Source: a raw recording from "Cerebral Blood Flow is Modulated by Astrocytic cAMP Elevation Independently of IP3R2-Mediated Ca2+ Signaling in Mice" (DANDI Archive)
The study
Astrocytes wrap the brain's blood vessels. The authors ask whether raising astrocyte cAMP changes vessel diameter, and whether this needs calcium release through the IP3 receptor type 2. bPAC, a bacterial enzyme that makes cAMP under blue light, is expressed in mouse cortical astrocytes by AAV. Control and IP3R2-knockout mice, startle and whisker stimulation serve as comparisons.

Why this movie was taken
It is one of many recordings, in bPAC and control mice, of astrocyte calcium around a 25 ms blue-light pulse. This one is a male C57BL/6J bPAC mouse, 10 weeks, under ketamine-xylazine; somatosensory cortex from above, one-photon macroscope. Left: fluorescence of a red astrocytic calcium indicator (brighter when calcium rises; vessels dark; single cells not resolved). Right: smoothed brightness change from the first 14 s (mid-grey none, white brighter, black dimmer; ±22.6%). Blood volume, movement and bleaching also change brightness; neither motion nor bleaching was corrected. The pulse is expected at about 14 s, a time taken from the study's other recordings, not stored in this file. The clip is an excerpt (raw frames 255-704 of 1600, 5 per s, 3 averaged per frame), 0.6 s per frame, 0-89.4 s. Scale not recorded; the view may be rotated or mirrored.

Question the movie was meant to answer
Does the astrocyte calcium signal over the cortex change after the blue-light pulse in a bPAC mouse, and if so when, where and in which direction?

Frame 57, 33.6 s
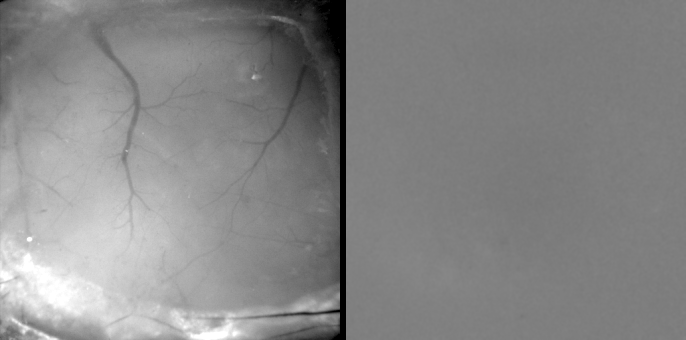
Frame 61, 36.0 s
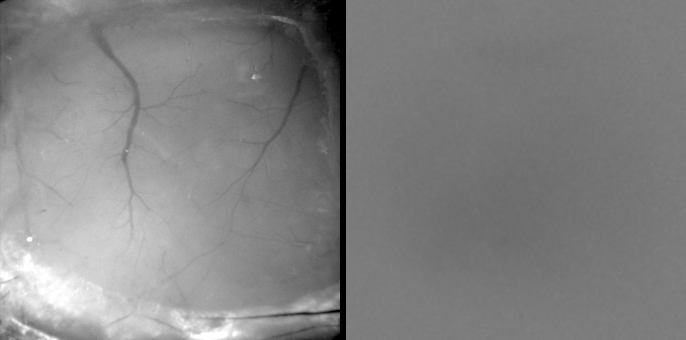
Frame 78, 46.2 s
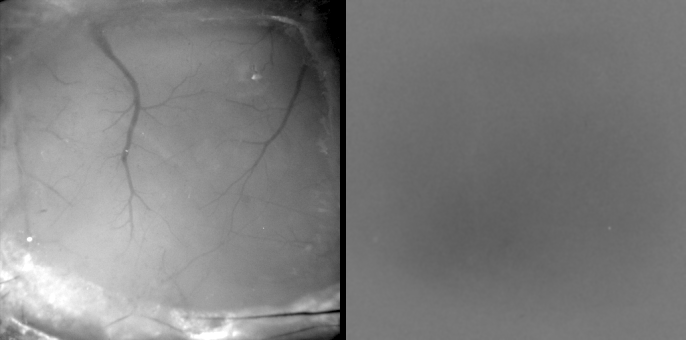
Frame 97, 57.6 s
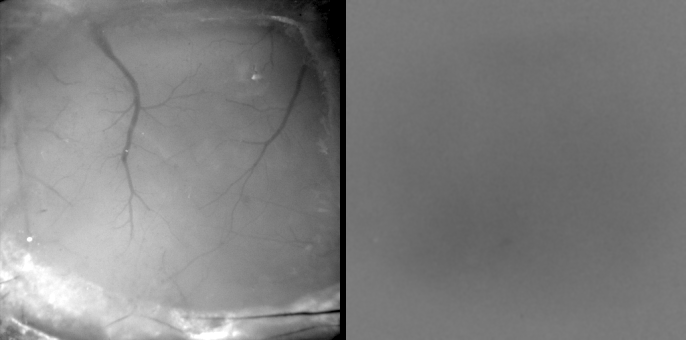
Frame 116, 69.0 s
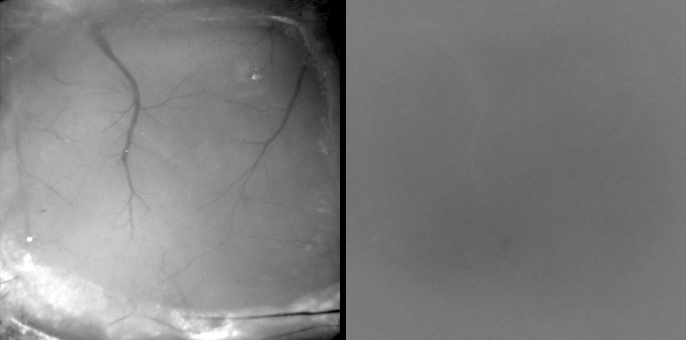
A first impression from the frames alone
Long plateau-like undershoot that outlasts the calcium rise several-fold. Seen: the signal falls to about 5% below baseline by roughly 42 s, then stays nearly level to 89.4 s with only slight flattening. Pre-pulse drift is too slow for the quick fall but could supply over half of the final level. Inference: extra blood in unresolved vessels, depleted stores, or lowered resting calcium could hold it. Another possibility not raised in the notes is astrocyte acidification: cAMP can drive glycogen breakdown and lactate production, and many red calcium indicators dim at lower pH. The dip could then report metabolism rather than calcium or blood.

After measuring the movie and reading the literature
Lasting dimming after a light-triggered astrocyte calcium surge
In all four recordings opened from mice with the light-driven cAMP enzyme, the brain surface ended up several per cent dimmer than before once the astrocyte calcium surge was over, with a time course that two control recordings lacked; what causes it was not tested, and wear of the indicator or extra blood could explain it as well as real astrocyte biology.

What was not tested comes first. No file here varies the excitation light, carries a calcium-insensitive red protein, or measures pH or blood, so the cause of the dip is open. And subtracting one of the two controls (97) removes the main movie's dip completely, while subtracting the other (142) leaves -2.7% in the centre. Its size alone is therefore within what fading can do.

Its course is not. After the astrocyte calcium surge, the most responsive tenth of pixels falls from +21.7% through baseline at 33.6 s to about -5% near 46 s, then stays level to the end. The centre bends 2.0 to 5.9% below a straight line in 4 of 4 bPAC movies, against at most 0.5% in 2 of 2 controls. The four movies cover at least two animals; I claim no more. The dip is deepest where calcium rose most. Shifts are at most 0.02 px, and averaging three frames cannot make so slow a signal.

'Plateau' needs correcting. The response-linked part recovers by 11 to 40% in all four movies, while background fading continues.

My narrow favourite is that red indicator molecules are lost faster while calcium is bound, as published for purified jRGECO1a (PMC4846379). Fitting this, vessel contrast falls as it does in fading controls, and in one animal two recordings differ in baseline and response as cumulative loss predicts. Against it: indicator, light dose and recording order are unknown, the calcium integral predicted the dip no better than the peak, depth does not rank strictly with peak between movies, and one movie recovers by 40%.

More blood is second. Blood dims cortical fluorescence (PMC12119086), and the study concerns flow. Resolved vessels lose contrast and show no edge darkening, but capillaries are invisible here. A sharpness score had risen, suggesting otherwise, but includes noise.

Calcium below rest and the reader's acidification predict the same map and timing. Nothing measured favours or excludes either.

The source paper could not be found; only its record was read. Nearest known is the bleaching of calcium-bound jRGECO1a; what remains is an in vivo dip of unsettled cause. Halving the light would decide first: bleaching predicts a shallower dip, the others no change. For now this is a caution for measuring calcium in such recordings.

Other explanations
1. More blood in unresolved vessels, about 25%. For: the study's title ties astrocytic cAMP to blood flow; blood dims cortical fluorescence (PMC12119086). Against: resolved vessels lose contrast rather than gain it and show no extra edge darkening (main -2.76% at centre, -3.15% far). This does not test capillaries, small arterioles or oxygenation; vessel width was not fitted.
2. Calcium truly below rest (emptied stores, stronger removal), about 15%. For: scales with response, partly recovers. Against: resting calcium would have to supply up to 12% of detected light (movie 13). No test available.
3. Ordinary bleaching with uneven rate, about 10%. For: control 97 subtraction removes the main movie's dip. Against: bend of 2-6% in 4 of 4 bPAC movies, at most 0.5% in 2 of 2 controls.
4. Astrocyte acidification, the reader's addition, about 8%. For: many red indicators are pH-sensitive (general knowledge). Against: nothing measured bears on it; same map and timing as 2. No test available.
5. Direct effect of blue light without bPAC, about 2%: no response or step in 2 of 2 controls; published photoswitching brightens mApple-based indicators.
Movement: shifts 0.00-0.02 px. Focus: a first sharpness score rose 3-8% in bPAC and 2-3% in controls, which spoke for focus change or more blood, but it includes noise; the noise-independent contrast measure fell instead.

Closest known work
Nearest opened: PMC4846379 (passages). Same: red indicator loss tied to bound calcium. Differs: purified protein, about 4-6 W/cm2. Left as new: only the dip itself after a bPAC-evoked astrocyte surge in vivo, cause open.
PMC12119086 (passages): blood alters calcium-insensitive GFP brightness in mouse cortex, widefield and two-photon. Differs: neurons, behaviour, no astrocyte cAMP.
PMC10487464 (passages): optogenetic Gq astrocytes, macroscope at 560/40 nm through thinned skull; small hyperaemia also in controls. Differs: Gq, vessels labelled; no undershoot passage found.
PMC5290324 (passages): blue-light trains dilate arterioles without opsins. Differs: 2 s trains.
PMC4468581 (passages): ChR2 astrocytes raise blood flow, which returns to baseline. Differs: flow measured.
PMC6981284 (passages): astrocyte calcium and cAMP in vivo; no match for 'undershoot' among passages returned.
PMC12554215 (abstract only): photoactivated cyclase in cortical astrocytes; no such dip in the abstract.

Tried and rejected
Display scaling: left panel agrees. Movement: shifts at most 0.02 px. Dilation of resolved vessels: no edge darkening, contrast falls. Straight drift: does not give the bend. Control subtraction: removes the main dip with 97, leaves it with 142, so inconclusive on size; centre dip in 13 and 21 survives both, in 26 only partly with 97. Peak versus integral: uninformative. Sharpness score: noise-contaminated, replaced. 'Top tenth' in controls: meaningless without a response. First script failed; last literature search refused, so acidification was not searched.

